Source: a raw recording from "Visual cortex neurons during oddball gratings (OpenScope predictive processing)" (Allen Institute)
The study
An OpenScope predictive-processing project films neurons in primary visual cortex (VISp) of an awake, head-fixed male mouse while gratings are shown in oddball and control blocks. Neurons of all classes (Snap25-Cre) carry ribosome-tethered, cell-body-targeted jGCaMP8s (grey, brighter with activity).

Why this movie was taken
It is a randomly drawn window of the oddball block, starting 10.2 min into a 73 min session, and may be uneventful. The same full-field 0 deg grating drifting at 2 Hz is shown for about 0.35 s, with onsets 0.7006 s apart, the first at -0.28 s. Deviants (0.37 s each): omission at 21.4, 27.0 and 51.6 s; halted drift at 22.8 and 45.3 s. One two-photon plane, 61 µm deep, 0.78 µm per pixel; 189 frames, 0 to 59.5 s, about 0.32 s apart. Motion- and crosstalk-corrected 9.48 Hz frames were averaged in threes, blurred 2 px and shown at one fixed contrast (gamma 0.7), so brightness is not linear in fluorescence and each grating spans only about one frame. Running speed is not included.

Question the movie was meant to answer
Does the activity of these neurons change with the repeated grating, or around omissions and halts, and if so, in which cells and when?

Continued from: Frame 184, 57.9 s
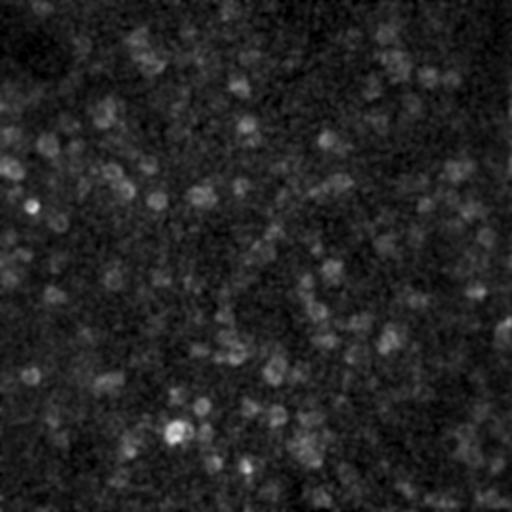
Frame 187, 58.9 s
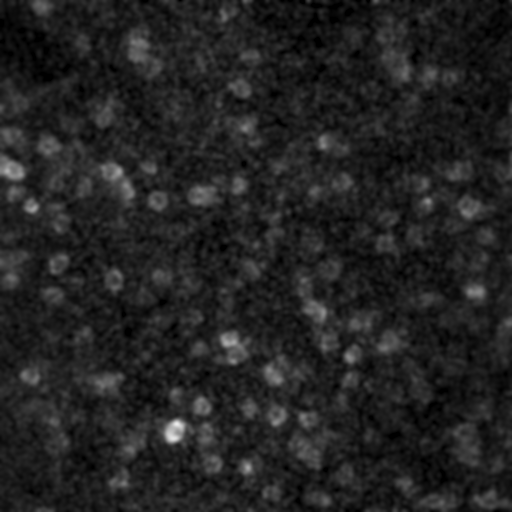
A few scattered neurons now rise and fall roughly in step with two consecutive gratings. A soma in the upper left of the patch and a ringed cell near the left edge brighten at 58.2 s, weaken at 58.6 s and brighten again at 58.9 s. A soma left of and below the middle barely changes at 58.2 s but nearly doubles at 58.9 s, so it joins only once. Both rises come near the end of a grating and the dip near the next onset, so visually driven spikes followed by calcium clearance could explain them. Two cycles may still match by chance, as in the first seconds, and several rings sharpen at the same moments, so axial movement may contribute.

The compact soma near the left edge loses much of its signal by 58.2 s, as after a short burst, and the lower compact soma fades more slowly. The brightest neuron stays near its usual level throughout, probably still firing. Most other somata remain dim, so any grating response here is limited to a few cells.

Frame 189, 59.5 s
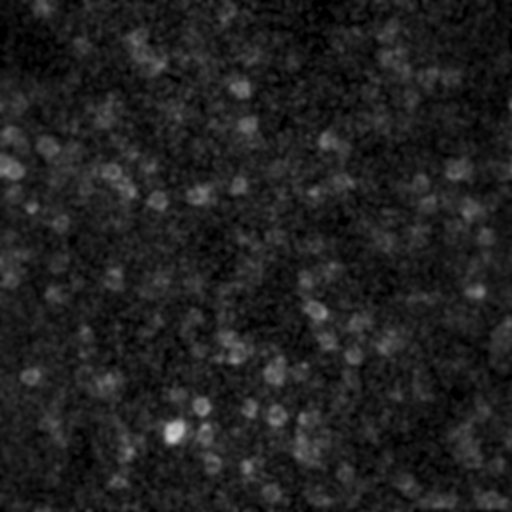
The neurons that seemed to follow two gratings fall quiet rather than respond to a third. The soma left of and below the middle loses most of its signal by 59.2 s, as calcium clears after a short burst, and stays low at 59.5 s, about 0.2 s into the next grating. The upper-left soma and the ringed cell near the left edge also fade without rebounding. This weakens the idea of locking in these cells, although this sample falls slightly earlier in the cycle, so a late response could be missed.

Two somata in the upper patch brighten at 59.2 s, around grating onset; one soon weakens and the other holds, so spontaneous firing is likely. The brightest neuron dips and partly recovers, probably with further spikes, though small axial shifts may contribute.

The window ends with sparse, shifting activity and no population-wide adaptation: the typical cell is as bright in the last third as in the first. Against this background all three omissions were followed within a second by activity in overlapping cells and a low in the brightest neuron. The two halts recruited different cells, so no halt response repeated. Arousal or running could still contribute.

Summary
In this superficial patch of visual cortex, each neuron's spikes admit calcium that brightens soma-tethered jGCaMP8s, and the signal falls as calcium is cleared. Retinal drive, local inhibition, feedback and arousal normally shape such firing, and the movie separates them only in part.

A few scattered neurons burst at a time while most somata stay dim. Single cells flare and fade within about a second (13.6 s, 16.1 s); the compact soma below the brightest neuron stays raised from 8.5 to about 22.8 s. The brightest neuron fires in bouts, peaking near 32.6, 41.8, 48.1, 51.0 and 56.0 s, and is on average about 20% higher 0.3 to 0.4 s after a grating's onset than near onset. After all three omissions it falls to about 0.6 of its usual signal and recovers once the grating returns. In the same second a scattered group, led by the compact left-edge soma, brightens and fades. Similar but weaker co-activation occurs at 8.5 to 9.2 and 57.9 s without a deviant.

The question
Yes for omissions, weakly for the gratings, and unclear for halts. Sixteen of about 158 sites rise after both of the first two omissions, and as a group they rise again after the third, about three times more than after any ordinary onset. The same group rises after all three omissions of a later oddball window, but less consistently in the control block, where omissions interrupt random gratings. The brightest neuron drops in all six oddball omissions.

About 25 sites fluctuate at the grating rate, against at most 12 at other rates, at differing phases. These modulations are small and vary between cycles, so they are hard to see by eye. The typical cell does not dim over the minute, so no adaptation is visible within it; the gratings had already been repeating.

The second halt (45.3 s) gives the brightest moment of the movie, in other cells; the first (22.8 s), on the tail of an omission, does not match it. Five deviants and unknown running limit this.

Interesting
1. The compact left-edge soma rises after all three omissions, and after three more in the later oddball window. Elsewhere, VIP interneurons in layer 2/3 ramp up when expected familiar images are omitted (PMC7043888), so a small VIP cell is a plausible guess; it could also be a larger soma cut near its edge. It bursts at other times too. The omission response is fairly certain, the identity a guess; post hoc staining would test it.

2. The omission group could carry a prediction error, respond to a longer gap, or reflect arousal. In related experiments omissions trigger broad task-independent signals in VIP and excitatory cells (PMC11787536), whereas a sequence study of layer 2/3 found no clear separate omission-only population (PMC10849505). Aligning traces with running and pupil, and comparing gaps in unpredictable sequences, would help.

3. The brightest neuron behaves oppositely: it loses signal when the grating is missing but stays high at both halts, so a stationary pattern seems enough to drive it. Confidence is moderate, as it also dips under ordinary gratings. Responses to static gratings would test this.

